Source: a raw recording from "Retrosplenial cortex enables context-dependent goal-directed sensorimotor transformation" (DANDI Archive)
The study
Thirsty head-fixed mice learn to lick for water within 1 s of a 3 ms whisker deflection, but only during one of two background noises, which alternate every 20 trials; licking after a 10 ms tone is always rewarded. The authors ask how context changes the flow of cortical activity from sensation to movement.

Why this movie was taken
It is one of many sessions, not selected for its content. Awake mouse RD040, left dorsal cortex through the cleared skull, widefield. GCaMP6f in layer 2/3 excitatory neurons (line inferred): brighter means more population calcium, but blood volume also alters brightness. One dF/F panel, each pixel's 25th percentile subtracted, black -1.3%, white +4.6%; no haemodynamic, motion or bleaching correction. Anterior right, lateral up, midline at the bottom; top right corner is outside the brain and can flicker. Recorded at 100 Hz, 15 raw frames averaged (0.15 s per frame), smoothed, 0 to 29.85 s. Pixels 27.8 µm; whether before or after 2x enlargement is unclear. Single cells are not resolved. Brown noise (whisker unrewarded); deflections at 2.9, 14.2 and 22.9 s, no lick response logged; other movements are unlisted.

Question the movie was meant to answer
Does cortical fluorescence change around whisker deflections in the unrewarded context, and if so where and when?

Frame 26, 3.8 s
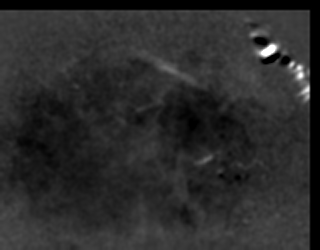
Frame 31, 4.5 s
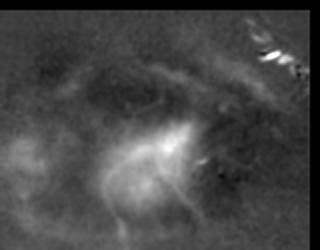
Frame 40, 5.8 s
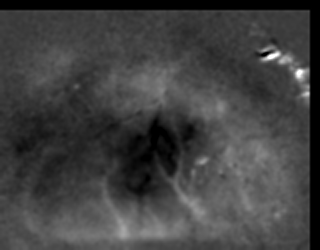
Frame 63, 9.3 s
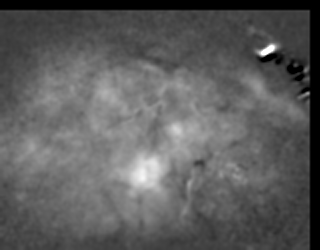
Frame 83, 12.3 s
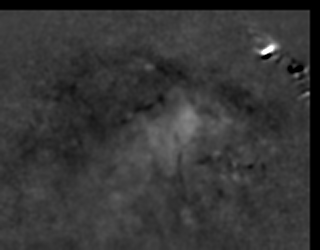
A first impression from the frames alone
Wide, deep darkening accompanies a limb burst instead of following it. Frames: at 7.5-7.7 s lateral and anterior cortex reach the display floor while the central-medial focus is bright, although at 6.8-6.9 s these areas were only modestly raised. A dip coinciding with the burst does not fit the usual one-second delay of local hyperaemia. Inference: widespread suppression around active limb cortex, a fast systemic blood-volume rise or vasodilation begun before movement, or brain tilt out of focus (vessels flip from bright to dark at this time). It is among the most extensive darkenings in the clip.

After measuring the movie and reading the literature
Front of cortex darkens as limb area lights
Once in this 30-second clip, for about a second, the front and side of a mouse's cortex dimmed widely while the presumed limb area lit up; the dimming probably marks the end of earlier frontal activity mixed with a brain movement, and it is not a rule in this mouse or the others.

Cause cannot be settled from this movie: there is no second wavelength, raw fluorescence, video or electrical recording. What is seen is one event in one mouse. At 7.2-8.4 s the presumed limb area brightens while frontal and then lateral cortex dim, the widest darkening in the clip.

The reader saw it correctly, but frontal cortex was not near rest beforehand. ALM stood about 2% above baseline at 6.9 s, so most of the fall is the end of a frontal bout. The lowest frontal level is also reached at other times, once with a quiet limb area. Only whisker somatosensory areas and, marginally, retrosplenial cortex go lower than elsewhere. Frontal cortex loses 1.2% in the frame before the limb area rises. The interpolated lead is only 0.10 s, less than a frame, so the order is suggestive.

Ordinary vasodilation should darken surface arteries against their surroundings. Here they are equal or slightly brighter, and darken clearly three seconds later. The test detected arterial darkening in 2 of 2 GFP cross-tests. Large dark events in three other GCaMP movies do show dark arteries. Arterial hyperaemia is therefore unlikely; veins and capillaries are untested.

Movement is a real contributor. At 7.2 s the pattern outside the brain shifts, with an apparent 0.75 px step, and the midline sinus drops. The sinus even half-falls together with frontal cortex, and subtracting it one-for-one removes most of the early frontal fall. Against movement alone, the first fall is graded by territory, the corner has not yet moved, and the dimming outlasts the sinus change. I withdraw the argument from speed: blood-linked falls in other movies are as fast, and relative to clip variability the GFP fall is steeper.

Does limb activity suppress its surroundings? Frontal cortex led in 4 of 4 low-frontal bursts, but these were chosen for low frontal signal. In 8 of 11 limb onsets here, and 20 of 21 in four other GCaMP movies, frontal signal rises or stays level. The overlap of bright limb and dark frontal frames is no more than chance (p = 0.24), and 0 of 4 other GCaMP movies repeat the event.

The passages of the source paper I read do not report it. The nearest paper I opened shows spike-confirmed orofacial deactivation after a learned whisker cue (PMC8285666). What remains new is a single uncorrected spontaneous example. I regard it as an ordinary transition between active regions, contaminated by movement. The useful lesson is that arteries did not darken, so the usual blood explanation fits poorly.

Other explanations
1) Brain tilt, focus or displacement as main cause: about 23%. For: corner, sinus and bridging veins flip at frame 49; sinus and frontal half-falls coincide (7.10 s); a wide +0.9% jump accompanies another corner change at frame 58. Against: the first 1.2% frontal fall comes with an unchanged corner and at most 0.15 px step, is graded by cortical territory, and outlasts the sinus dip.
2) Blood volume, including vasodilation from the earlier frontal bout: about 15%. For: no correction applied; blood-linked falls elsewhere in the dataset are just as fast. Against: artery minus surround is +0.12 to +0.27% (tongue/jaw-frontal mask) and 0 to +0.14% (lateral mask) at frames 48-55, versus -0.65 to -0.68% at 10.05-10.35 s. Positive control: 2 of 2 cross-tests in the GFP movie detect arterial darkening (-0.54, -0.64%); 3 cross-tests in two GCaMP movies did not give a clear negative at the trough (+0.02, -0.19, +0.17), where arterial darkening was not independently established. Masks come from the late event. Veins and capillaries are not tested.
3) Active neural suppression around the limb area: about 7%. For: frontal half-fall precedes limb half-rise in 4 of 4 low-frontal bursts, leads 0.37, 0.10, 0.24, 0.23 s, but these were picked because frontal cortex was low. Against: 8 of 11 limb onsets here and 20 of 21 in other GCaMP movies come with level or rising frontal signal; joint frames 9 against 6.3 by chance, p = 0.24; raw frontal-limb correlation is +0.33.

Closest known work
Nearest opened: PMC8285666, Esmaeili et al. 2021: widefield and spikes show fast transient deactivation of orofacial sensorimotor cortex (tjM1) while neighbouring areas activate. Same: tongue/jaw cortex falls as another region rises. Different: whisker-evoked, trial-averaged, confirmed with spikes, linked to withheld licking. Left as new: only a single uncorrected spontaneous event.
PMC6474656 (not opened; search abstract): human negative BOLD in other body-part areas during hand and foot movement; similar idea, other species and signal.
PMC12119086 (opened): large GFP changes at movement onset from haemodynamic occlusion, and brain movement as a likely cause of an initial fast decrease in some neurons; supports the artefact rivals.
PMC9671502 (opened): a negative phase before self-initiated lever pulls lasting seconds; different.

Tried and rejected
Speed of the fall as evidence for calcium: used in my first draft, withdrawn after a check. Frontal-limb antagonism as a rule: raw correlations are +0.33 here and +0.61 to +0.74 in other GCaMP movies; the -0.69 after global-mean subtraction is forced by that subtraction. Texture skew in the dark region did not separate blood from calcium. The anterolateral bright band was no proxy (correlation -0.06). Sinus regression: slope 0.36 leaves the dip, unit slope removes its early part.
Processing: baseline subtraction (25th percentile) sets the zero, so 'below baseline' is partly a display choice; 0.15 s averaging makes a 0.10 s lead unresolved; 2x enlargement, smoothing and clipping cannot create the sign change; this excerpt cannot give a rate for the session.

